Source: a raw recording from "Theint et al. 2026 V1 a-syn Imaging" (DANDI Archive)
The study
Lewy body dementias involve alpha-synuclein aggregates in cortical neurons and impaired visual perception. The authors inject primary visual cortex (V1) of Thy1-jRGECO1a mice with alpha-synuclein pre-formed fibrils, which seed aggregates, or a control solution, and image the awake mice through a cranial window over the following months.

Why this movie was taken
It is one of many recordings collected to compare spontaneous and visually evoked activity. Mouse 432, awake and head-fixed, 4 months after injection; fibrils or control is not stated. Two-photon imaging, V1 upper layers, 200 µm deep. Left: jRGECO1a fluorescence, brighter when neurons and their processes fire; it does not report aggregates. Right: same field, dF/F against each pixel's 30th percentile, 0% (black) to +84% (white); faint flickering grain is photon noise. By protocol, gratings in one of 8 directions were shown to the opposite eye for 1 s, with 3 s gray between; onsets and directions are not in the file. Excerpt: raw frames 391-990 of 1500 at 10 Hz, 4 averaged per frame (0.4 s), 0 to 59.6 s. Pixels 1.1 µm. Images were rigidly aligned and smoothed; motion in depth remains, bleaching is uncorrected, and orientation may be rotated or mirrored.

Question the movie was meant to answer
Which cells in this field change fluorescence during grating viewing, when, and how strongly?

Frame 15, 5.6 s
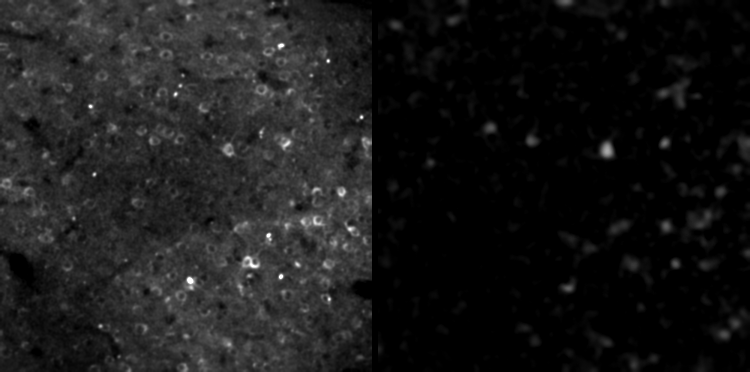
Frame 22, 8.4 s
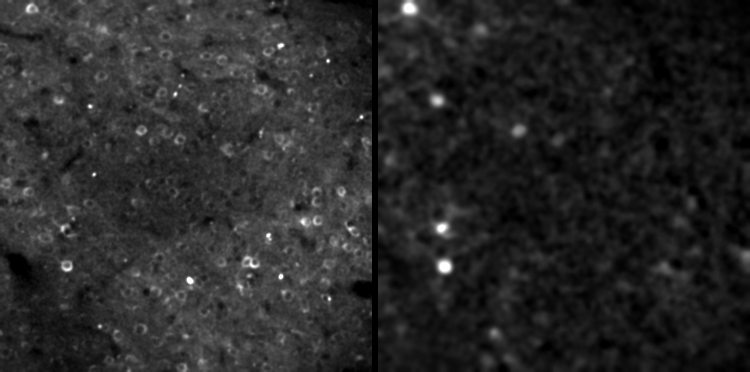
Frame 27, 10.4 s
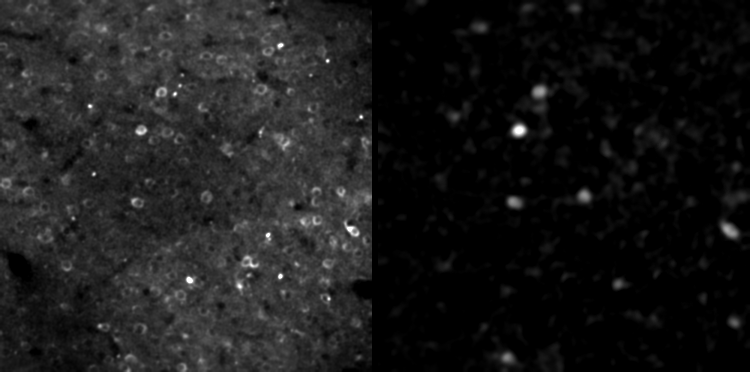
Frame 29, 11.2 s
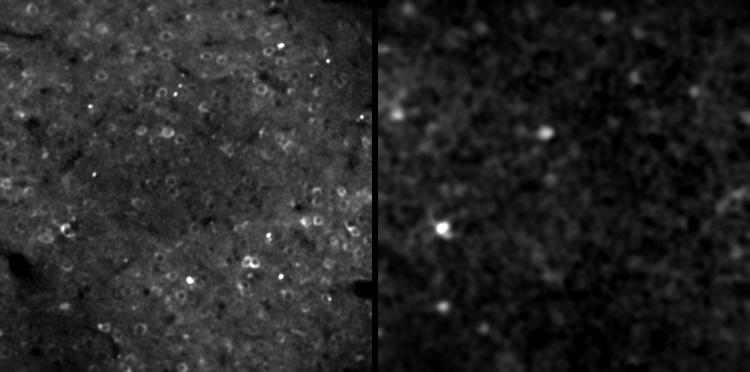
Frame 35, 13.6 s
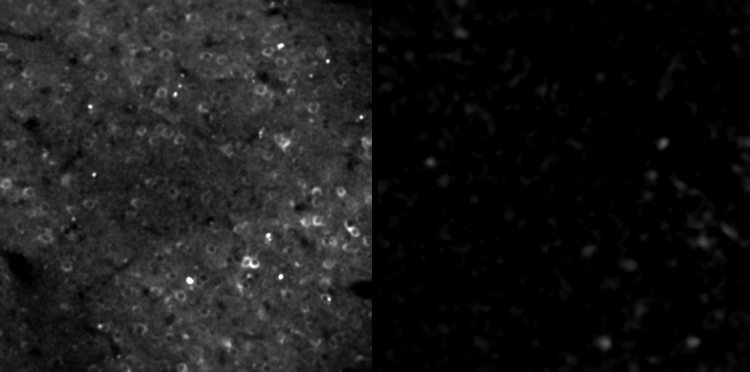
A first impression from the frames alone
Nearly the same constellation of somata and patches appears at 5.6 and 17.6 s, three trials apart. Seen: the two close-ups match closely. The central soma, the small oval, a hook-shaped patch and several weaker spots fall in the same places, while the central soma is much brighter at 17.6 s. Parts of the pattern also occur at 13.6 and 21.6 s. This is not explained by the eight-trial repeat. Inference: an orientation-tuned ensemble may answer two directions of one orientation that happen to be three trials apart in a fixed order. Alternatively, a common untuned ensemble, or a stereotyped displacement at each grating, could recur.

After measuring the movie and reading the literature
Same neurons answer two different grating trials
Much the same small group of visual cortex neurons lights up in two trials 12 seconds apart and again when both come round in the next eight-trial cycle, most simply because the two gratings are related (perhaps same orientation, opposite motion), which is ordinary tuning.

No stimulus log exists for this clip, so which directions were shown cannot be tested. What can be tested is whether the same cells return, and when.

They do. After correction for overall brightness, the frames at 5.6 and 17.6 s are more alike than 99.97% of separated frame pairs. With every-trial sites removed, trials 1 and 4 correlate at 0.34, third of 105 trial pairs, just past the 95% limit for a best-of-105 result. Both halves of the field show it whichever way it is split, but few cells carry it: without the ten strongest contributors it drops to 0.07. A noisier two-frame baseline also weakened it to 0.07.

Several named details are less specific than the reader thought. The central soma is barely brighter the second time (52 versus 62%) and is stronger in trial 7; the oval answers most trials; the hook is weak.

Two rules describe the specific part. Responses return every eight trials, and positions three or five apart in the cycle also resemble each other (p=0.0003). The second rule survives leaving out the positions that prompted it (p=0.0023) and holds when only trials from different cycles are compared. It repeats in 2 of 2 other movies with a clear eight-trial repeat, one from the same mouse and one from another. Of the three remaining movies, one gives p=0.023 without any eight-trial repeat and two show nothing at the chosen phases. Among reliably responding cells, the second-best position lies three or five away in 17 of 19 here, and in 6 of 9 and 10 of 15 in the other two movies.

Movement is an unlikely cause: removing shift and blur patterns, or components seen between responses, leaves the match. Depth motion was not measured directly. Frame averaging and excerpting cannot make an eight-trial period.

The simplest account is ordinary tuning under a repeating stimulus order. That trials 1 and 4 were opposite directions of one orientation is an inference, about 60% likely. The pairing it requires ranks first, first and fifth of 105 in the three informative movies, but a direct test against the alternative three-or-five pairing does not separate them in any of the three. Neighbouring directions remain a serious rival.

The nearest paper opened, PMC7092962, already reports sizeable null-direction responses in superficial mouse V1, and PMC6181368 reports tuned jRGECO1a responses to eight directions. The source paper could not be opened and the injection group is unknown, so no link to alpha-synuclein can be drawn. What is left is practical: the hidden grating order can be partly read from the neurons.

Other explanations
- Neighbouring directions or orientations rather than opposite ones: about 32%. For: both possible 3/5 pairings are raised and statistically inseparable. Against: pairing rank 1, 1 and 5 of 105; classes 4 apart least alike in this clip only.
- Common untuned ensemble as the whole cause: about 3%. For: central soma and oval respond on many trials, and much of the visible likeness is theirs. Against: the match survives dropping every-trial sites and recurs in T9 and T12.
- Stereotyped movement: about 3%. Against: regressing out x, y and blur patterns leaves r=0.22, rank 3; removing ten off-phase components leaves 0.24, rank 3, though removing five cut the 9-12 match to 0.14; other phases lack the match. Depth motion was not measured directly; only a blur proxy was used, and not in the other movies.
- Chance or spontaneous/arousal event: about 2%. Against: recurrence across blocks and in two movies. Running and pupil are not in the data.
- Processing of raw data. Duplicate frames and saturation are excluded. The clip is a single plane, so there is no projection. Averaging 4 frames cannot create an 8-trial period; it blurs onset by up to 0.4 s. The whole-clip percentile baseline is common to all frames, and excerpting only limits classes to two trials. Rigid alignment leaves depth motion, as above.

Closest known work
- PMC7092962 (nearest; passages opened). Same: two-photon mouse V1 gratings; superficial neurons respond more to the null direction, with direction modulation of 0.22 in superficial layer 2/3 strong responders, so opposite directions share cells. Differs: known directions, population tuning curves. Left as new: nothing biological; only that the grating order can be partly read from files lacking it.
- PMC6181368 (passages opened). Same: Thy1-jRGECO1a, layer 2/3 V1, 8 directions, tuned subsets. Differs: anesthetised, no injection.
- PMC8397766 (abstract only). Stable V1 grating responses across sessions; not pairing of directions.
- PMC5519560 (abstract only). Reliable neuropil responses to gratings.
- PMC8643497 (abstract only). Cortical dysfunction after alpha-synuclein seeding; this pattern is not mentioned in the abstract.

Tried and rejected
- Two-frame pre-trial baseline: T1-T4 fell to 0.07, rank 7, and 9-12 to 0.00. I used a 4.4 s running-mean baseline instead, an analyst's choice.
- Phase dependence of the 3/5 excess: absent one frame later here (0.040, p=0.15), and absent one frame early in rec_16236012 and rec_16236315 (p=0.75, 0.38). Phases were chosen from inter-trial and lag-8 similarity, not from the 3/5 rule.
- The opposite-direction pairing tested directly against the alternative was not separable in the three informative movies. It was separable in rec_16236228 (0.108, CI 0.049-0.167), but that movie has no clear 8-trial repeat and unknown alignment, so I do not count it.
- rec_16236228 gives p=0.041 for the 3/5 rule at one other phase; also not counted.
- p-values are uncorrected for the several analyses tried.

